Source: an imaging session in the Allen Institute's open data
# A motor cortex neuron that earns water, and the distant sites that can fire it

A mouse was given a water spout that moved only when one neuron in its motor cortex was active. The neuron chosen for this job turned out to be an unusual one. Light aimed at a single cell in this cortex normally quietened the neighbourhood and did little farther off. Yet brief stimulation at any of five sites, 380 to 485 µm away, made this neuron burst on 36 to 63% of attempts. These routes were present before the day's training began.

The neuron then earned water on 83% of trials while bursting less often than it did at rest. The only hint of learning in those fifteen minutes lay in when it fired. All of this comes from one session in one mouse, and it describes a case rather than a rule.

## The circuit and the experiment

Layer 2/3 of motor cortex is a network of excitatory pyramidal cells that contact one another and share a pool of inhibitory interneurons. A brain–computer interface makes learning in this network easy to locate, because the experimenter decides which cell matters. In other work with this task, mice raised the activity of that "conditioned neuron" within tens of trials while most nearby cells changed little (Daie and colleagues, bioRxiv 2026, PMC12991118).

This mouse was a four-month-old female in her second recorded training session. Her excitatory neurons made the calcium indicator jGCaMP8s, and a virus supplied the light-gated channel ChRmine, in a form concentrated in cell bodies. A field about 1 by 0.5 mm, 155 µm deep in primary motor cortex, was imaged 58 times a second. It held 100 cell bodies with clear activity of their own. Activity is given as ΔF/F, the change in brightness relative to baseline. Distances are approximate, because the scale had to be inferred from the size of the cells.

On each of 87 trials a tone sounded, and the conditioned neuron had ten seconds to bring the spout within reach, where a lick released water. Three to four minutes of rest came before and after the task. At the start and end of the session, a laser was aimed at 50 cell-sized sites in turn with 62 ms pulses, about 20 times each before the task and 15 times after. Body movement and pupil size were not available. Behavioural times allow for a clock offset of about 0.3 s, estimated from the tissue's responses to tones and licks.

## 1. The conditioned neuron succeeded without firing more

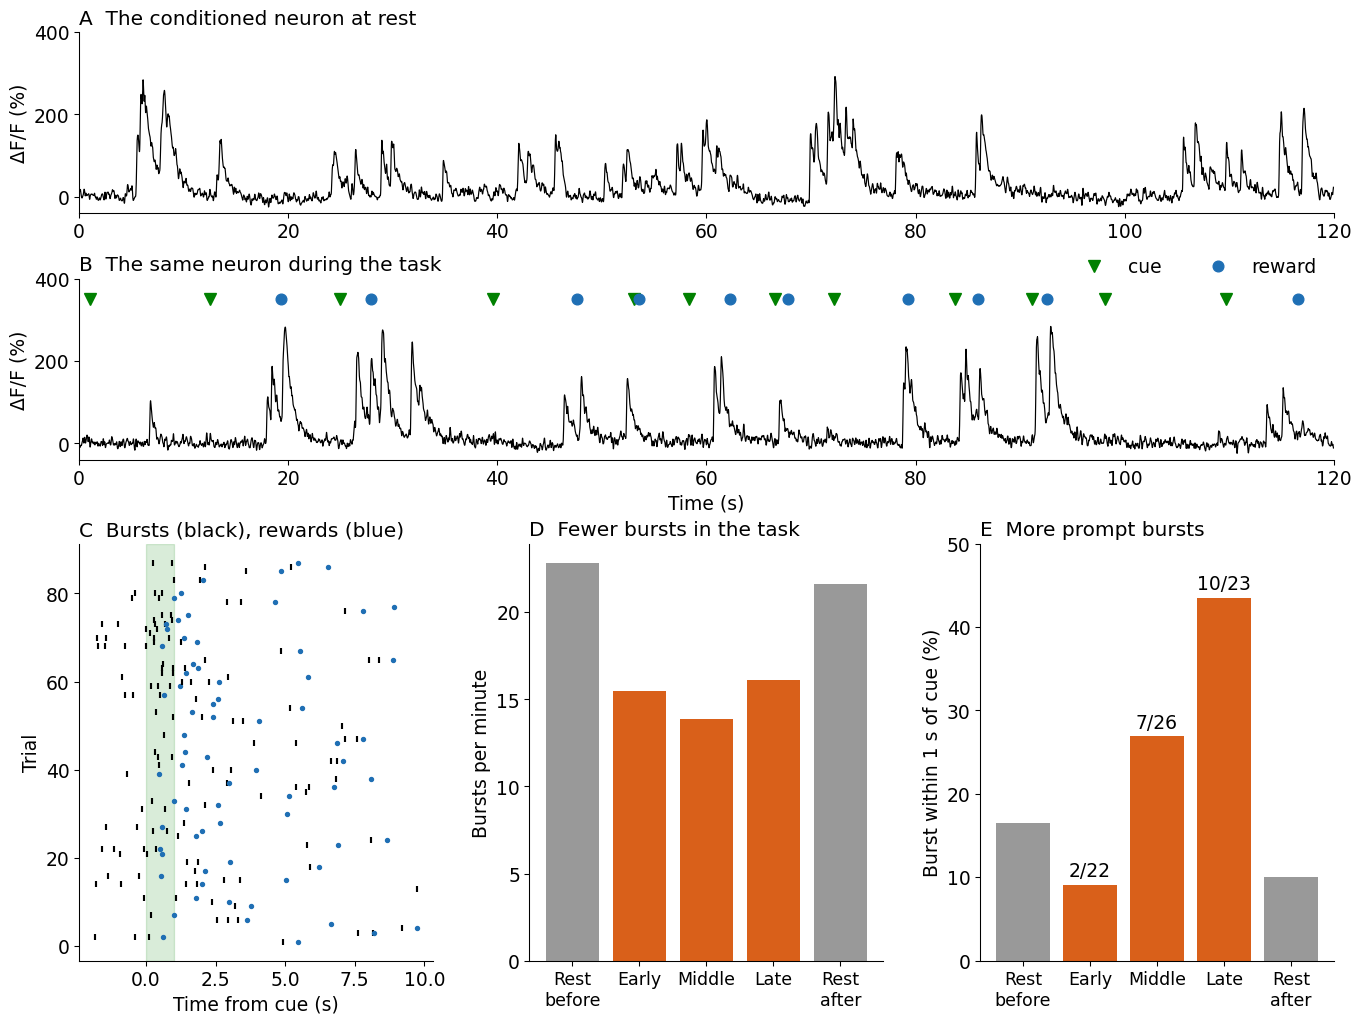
The conditioned neuron was a large, bright cell whose activity came in abrupt calcium jumps, probably bursts of several spikes. A typical burst added 130% ΔF/F and, when isolated, fell by half in 0.4 s. Bursts came in clusters: 56% followed the previous one within 1.5 s, against 35% expected from random timing, and silences lasted up to 30 s. It produced about 17 bursts a minute, more than any other cell. The median cell had two or three detectable events a minute, although small events in dim cells will have been missed.

One or two bursts were usually enough to bring the spout in. A burst preceded 67 of the 72 rewarded arrivals by about two seconds or less, and no other cell came close to predicting the spout's movement.

The experimenter's note on the session reads "good learning", but the usual signs are absent. The mouse won exactly 24 of 29 trials in each third of the task. The neuron burst 23 times a minute at rest beforehand, 15 times a minute during the task, and 22 times a minute at rest afterwards (panel D). Its bursts grew by about a sixth relative to a fading baseline, but not in absolute brightness. Its average calcium signal was not reliably different from rest.

Resting activity alone would have done about as well. After silences like those that preceded real trials, a ten-second stretch of rest contained a burst 91% of the time before the task and 76% after it. The actual success rate of 83% lies between the two. The probable explanation is that a naturally bursty cell met an easy threshold, leaving little pressure to fire more.

## 2. Its bursts may have moved towards the cue

On trials that began with the neuron silent for at least two seconds, it burst within a second of the tone on 2 of 22 early trials, 7 of 26 middle trials and 10 of 23 late trials (panel E). That is a rise from 9% to 43%. At rest, after equally long silences, the chance of a burst in any one second was 10 to 16%.

The evidence is weak. The trend has a chance probability of about 0.03 to 0.09, depending on which small bursts count. The one-second window was chosen after seeing the data, and longer windows give weaker trends. The median time to bring in the spout, with failures counted as slowest, was 3.3 s early, 3.7 s in the middle and 1.9 s late, with no reliable trend across all trials.

About a third of the other cells responded around the tone and the spout's return to its starting place, so a trial-start signal was available locally. If the shift is real, one guess is that this signal gained access to the conditioned neuron. Another is that the mouse began making a movement at the tone that happened to involve the cell. The recording cannot separate them.

## 3. The surrounding cortex followed the reward, not the burst that earned it

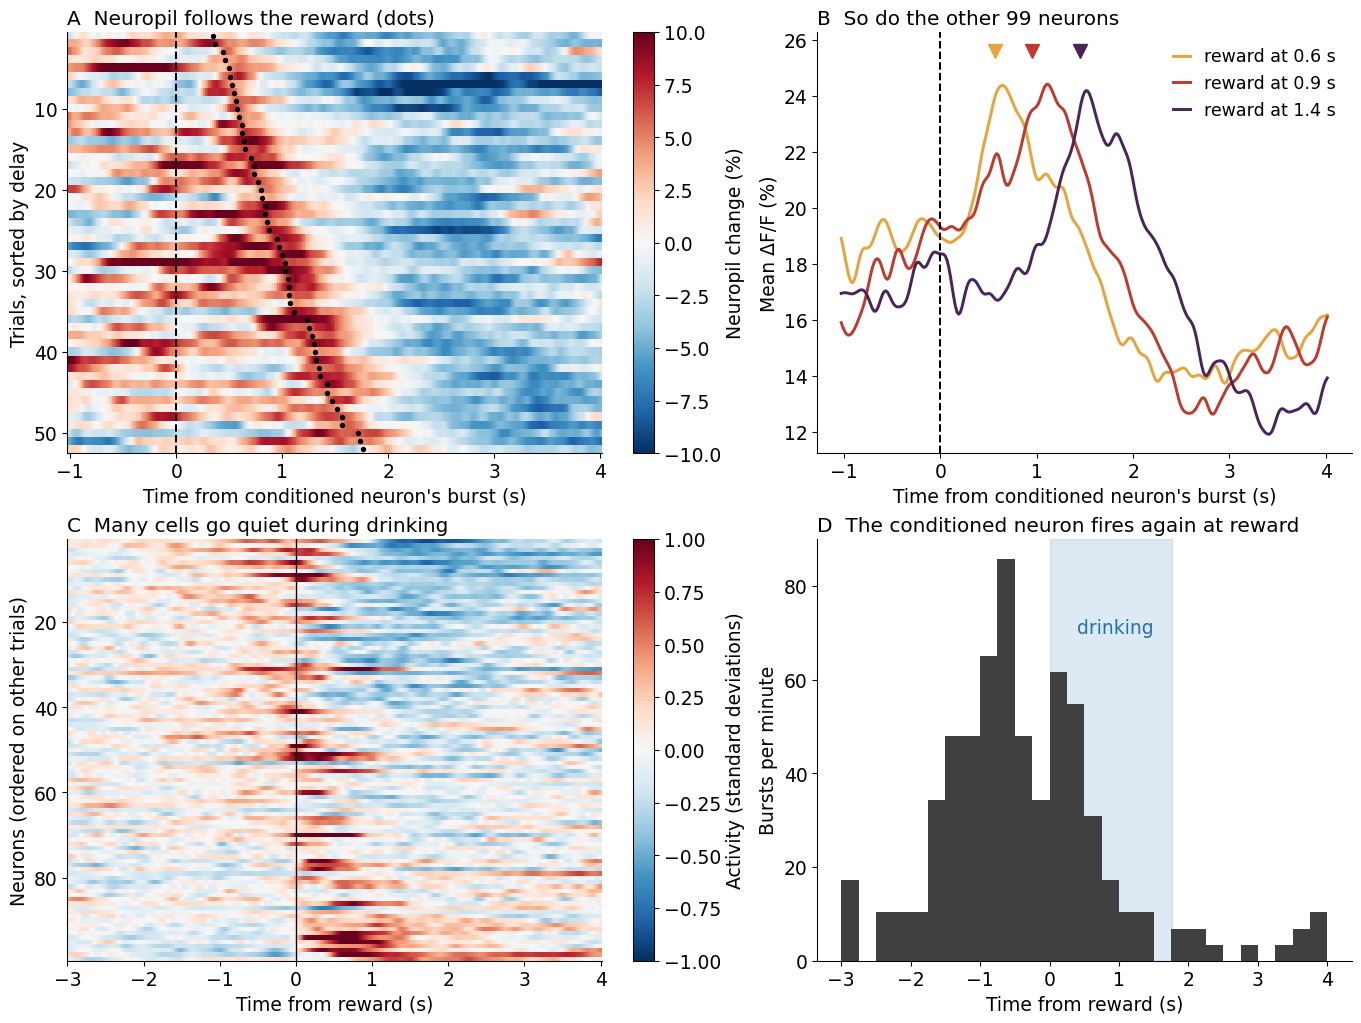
The interface provided an accidental experiment. The spout began its run anywhere from 0.04 to 1.2 s after the triggering burst. This delay was unrelated to the size of the burst and probably arose in the equipment, for which Daie and colleagues report a variable lag of about half a second. On 52 trials with a clear first burst, reward therefore came 0.35 to 1.8 s later, which separates the command from its consequence.

The population kept time with the consequence. The other 99 neurons rose to a peak and then fell, and this wave came 0.97 s later for each extra second of delay (panel B). The neuropil, the mesh of axons and dendrites between the cell bodies, did the same (panel A). On the 21 trials where the spout waited more than half a second, only one other cell became reliably more active with the burst. Twenty did so at the reward.

At rest, too, the conditioned neuron had few partners, like most cells here. Its median correlation with other cells was 0.03 and its highest was 0.22. The burst that won the water was thus a nearly private event within this plane. The large population response around reward probably reflects the sensation of the approaching spout and the start of licking.

The conditioned neuron also answered its own success (panel D). On 21 of the 52 trials it burst again within 0.4 s after reward, against 13 expected if the delays were shuffled between trials (p = 0.003, for a window chosen after seeing the data). Licking alone seems not to be the cause, since only 8 of 115 licks that followed a pause came with a burst. Some of this neuron's activity around reward is therefore probably an effect of the outcome, and could be mistaken for its cause.

## 4. The network was excited as licking began and quietened after the reward

Of the other 99 cells, 78 changed their activity at the tone, at the spout's arrival or during drinking. At arrival, 35 were more active than while the mouse waited, and 10 were less active. The mouse then licked about 6.5 times a second for a median of 1.8 s, and the balance reversed. From 1 to 2.5 s after reward, as drinking wound down, 42 cells were suppressed and 16 were excited (panel C of the figure above).

Some of that dimming could be optical. Two bright cells with almost no activity of their own also dimmed, by up to about 10%, as they might if vessels dilated or the brain shifted. But sharp calcium events, which slow dimming should barely affect, became rarer as well. Cells picked as suppressed on half the trials dropped from 4.2 to 1.6 events a minute on the other half, below their resting rate of about 3. Sixteen cells showed the fall individually in their events. Across all the cells it was 20%, which only brought the population back to about its resting level.

The first lick after a pause had the opposite effect. It excited 30 to 40 cells, suppressed about 10 and brightened the neuropil by 6%. The cells it excited tended to be those excited at the spout's arrival (correlation 0.6 to 0.7).

This patch of cortex therefore seems more engaged by waiting for the spout and starting to lick than by drinking. Licking itself may not be what quietens it, since the dip was deepest about 2 s after reward whether the bout lasted 1.3 or 2.4 s. A plausible reason is that the body holds still once water arrives, so that movement-related input to the cortex falls. That remains a guess without a record of the limbs.

## 5. Five distant sites could fire the conditioned neuron

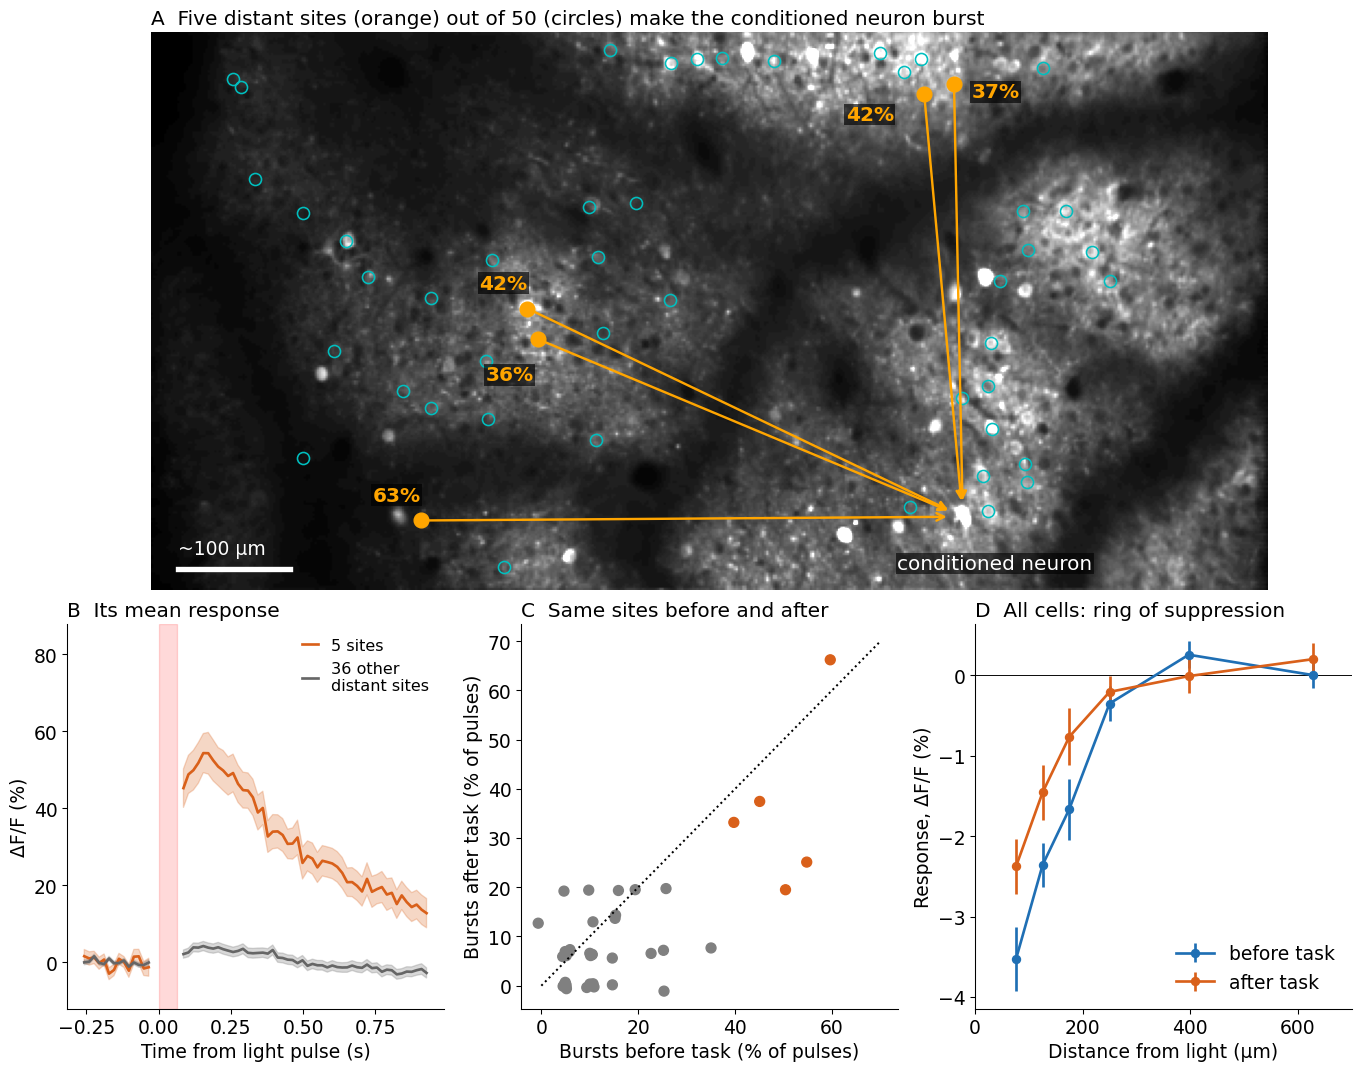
Strong long-range influence was rare. Among 3,815 pairings of a stimulated site with a cell more than 200 µm away, only seven showed clear excitation, where shuffled data gave about 0.1. One showed suppression. The seven converged on just four cells, and three of them ended on the conditioned neuron.

Counting that neuron's bursts reveals more of its inputs. The best five of the 41 distant sites evoked a burst within a quarter of a second on 44% of pulses overall, against 9% for the other 36 sites (panels A and B). Bursts in equal windows between pulses ran at about 5%, so a few other sites probably had weaker effects. The response was largely all-or-none, with either a burst close to the natural size or nothing. The five best sites before the task, tested afresh after it, gave bursts on 36% of pulses against 6% for the rest.

Good visibility does not explain why this cell stood out. The next ten most cleanly recorded cells had no such inputs. Nor was it simply startled by each pulse, since most sites did nothing.

One possible mechanism is strong horizontal excitation reaching a cell that sits near its burst threshold. Other work has described a minority of cortical pyramidal cells that fire more than their neighbours, and it has been proposed that some collect unusually strong inputs (Setareh and colleagues, Frontiers in Computational Neuroscience 2017, PMC5480278). Conditioned neurons are chosen partly for being active, so the choice may favour such cells.

Three observations limit this reading. First, two pairs of the sites lay only about 30 µm apart, so there may be three sources rather than five. Second, the neuron seems to be light-sensitive itself, since a pulse about 40 µm away fired it on 34 of 35 attempts. Light striking its axon, or a stray focus of the laser, could mimic a connection. The strongest distant site acted quickly enough for that, although it did not excite the neuron's two light-sensitive neighbours. At two other sites the median burst began about 100 ms after light onset, when the pulse had ended, which better fits a synaptic route. Third, the cells at the five sites did not fire with the conditioned neuron at rest (correlations all below 0.1). There is no sign that they usually drove it.

The task did not strengthen these routes (panel C). Their success was 50% before and 36% after, and that of the other sites 11% and 6%. Most of the fall came in the session's last minutes, when the neuron had grown quiet. For the first eight minutes of the second block, the five sites still worked on 45% of pulses.

## 6. The usual effect of stimulation was to suppress the neighbourhood

Stimulation reliably drove a cell at 43 of the 50 sites, typically by about 120% ΔF/F. These responses hardly adapted, retaining 95% of their size after the task. They were also far beyond most cells' habits. Among the 27 most strongly driven targets, the median cell produced just one natural event of comparable size in 22 minutes of rest and task, and nine produced none. These cells were capable of large responses but seldom received the input for one.

About half the cells 15 to 30 µm from the light were excited too, probably directly, so a pulse often drove a small cluster rather than one cell. Beyond 50 µm the sign reversed (panel D). Cells 50 to 200 µm away dimmed by 2.0% ΔF/F on average, and this ring appeared around 47 of the 50 sites. Small as that sounds, it meant 35% fewer calcium events in the following quarter of a second. The suppression was deepest at about 0.2 to 0.3 s and had vanished by a distance of 300 µm. It was greater in more active cells and, beyond 100 µm, about twice as large in cell bodies as in the neuropil, as a loss of spikes would be.

Similar surrounds are known in auditory and parietal cortex (Journal of Neuroscience 2025, PMC11905346). The likely route runs from the stimulated pyramidal cells through local interneurons, which were not recorded here. Against the simplest version of that account, more strongly driven targets did not produce measurably deeper rings.

The ring held steady through the first stimulation block and was weaker after the task, 1.5% against 2.5%. This need not be learning. The cells lost about 40% of their brightness above background over the hour, and the ring was weakest in the final minutes, after the event described next.

## 7. One stimulated cell lost control of its calcium

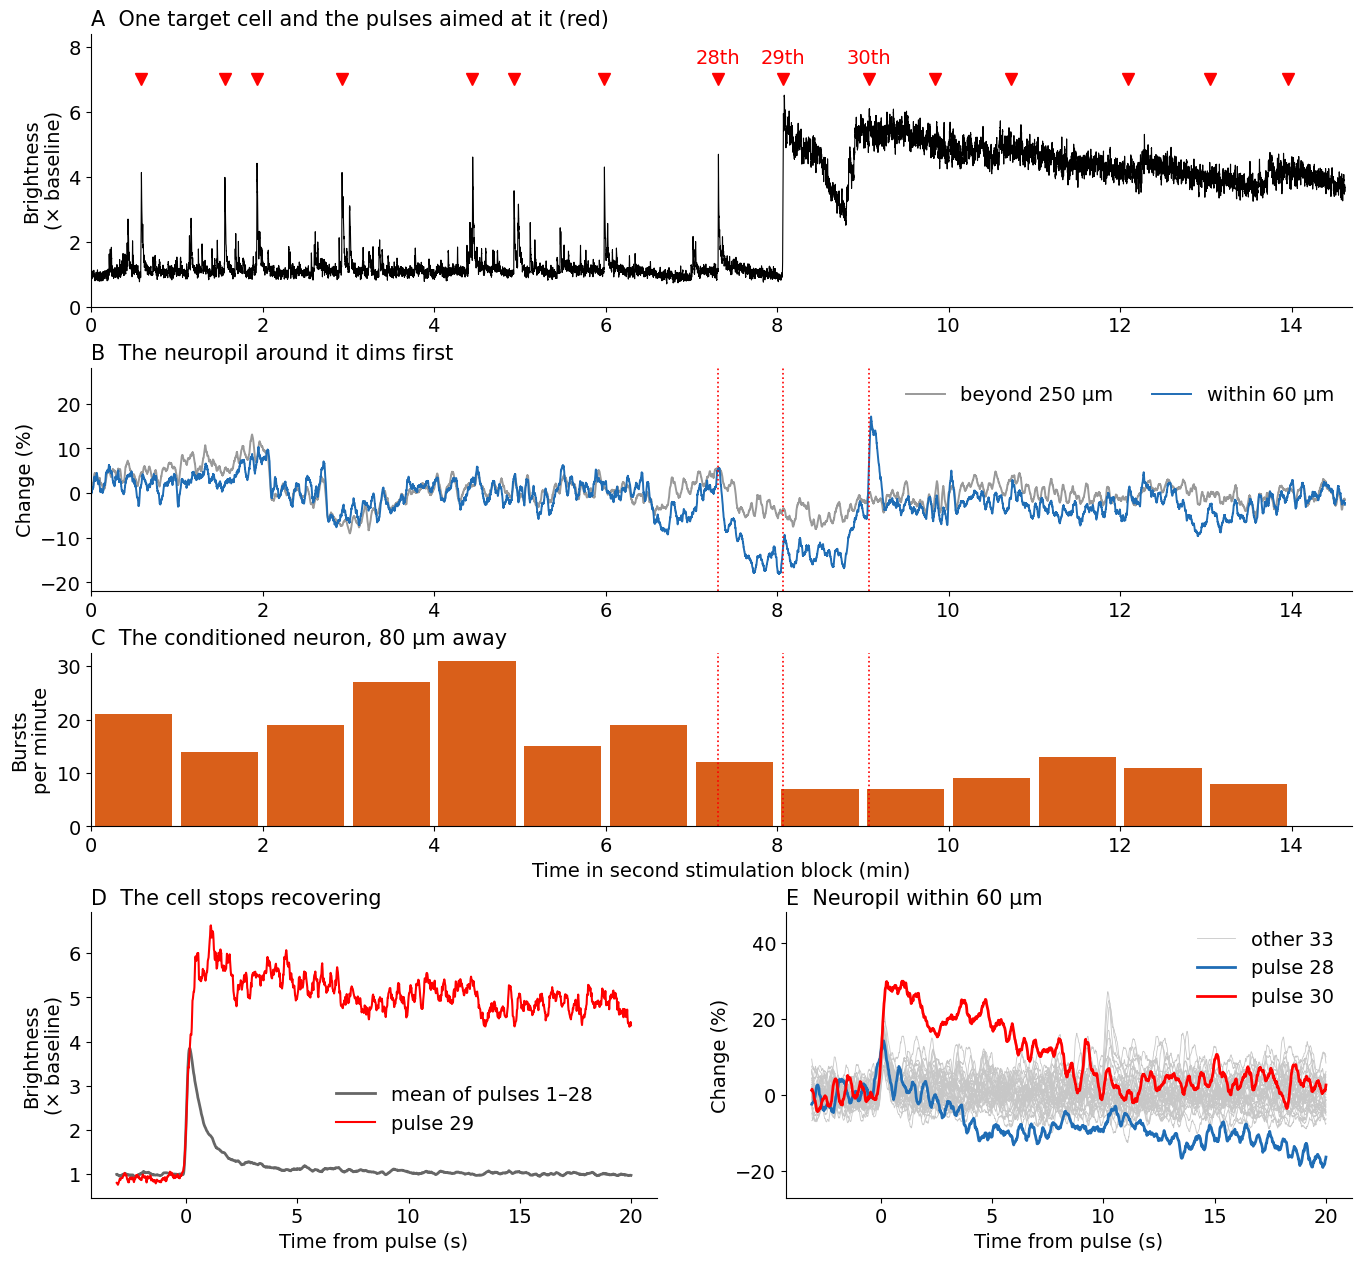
One target, about 80 µm from the conditioned neuron, responded more strongly than any other in the first block. For 28 pulses it rose to about four times its baseline brightness and was halfway back within 0.7 s. On the 29th it rose to six times baseline and stayed high (panels A and D). It sagged over 45 s, climbed again without being stimulated, and was still at nearly four times baseline when the recording ended six and a half minutes later. Six further pulses drew almost no response.

The surrounding tissue showed no such step, which rules out a shift of focus. None of the other pulses to responsive targets, nearly 1,500 that could be followed for half a minute, left anything similar.

The trouble seems to have begun earlier. After the 28th pulse, 45 s before the plateau, a patch of neuropil centred on the cell dimmed by about 15%, against 4% far away, and stayed dim for a minute and a half (panel B). The 30th pulse did the opposite (panel E). Tissue within 60 µm brightened by about 30% and took roughly ten seconds to recover. One to three seconds after that pulse it was up by 21%, whereas no other pulse to the same site reached 10%.

The probable cause is light-induced injury: a leaky membrane, a flood of calcium, and then perhaps the release of glutamate or potassium onto the neighbours. Whether the cell died is unknown. The conditioned neuron slowed from about 20 bursts a minute to about 10 for the rest of the session (panel C). Its decline began roughly a minute before the plateau, close to the time of the dimming. The two may be unrelated, but the circuit mapped after the task was not simply the earlier circuit plus learning.

## What this session suggests

In this patch of motor cortex, most excitatory cells seldom fired strongly, and forcing one or a few to fire suppressed their neighbours. A few cells could be recruited from hundreds of micrometres away, and the clearest of them was the one connected to the spout. Its existing bursts were sufficient for the task, and the surrounding network responded mainly to what those bursts brought about. A reasonable guess is that such a cell lets learning work on the timing of inputs it already has. Testing that would take a harder threshold and conditioned neurons with and without these distant inputs.

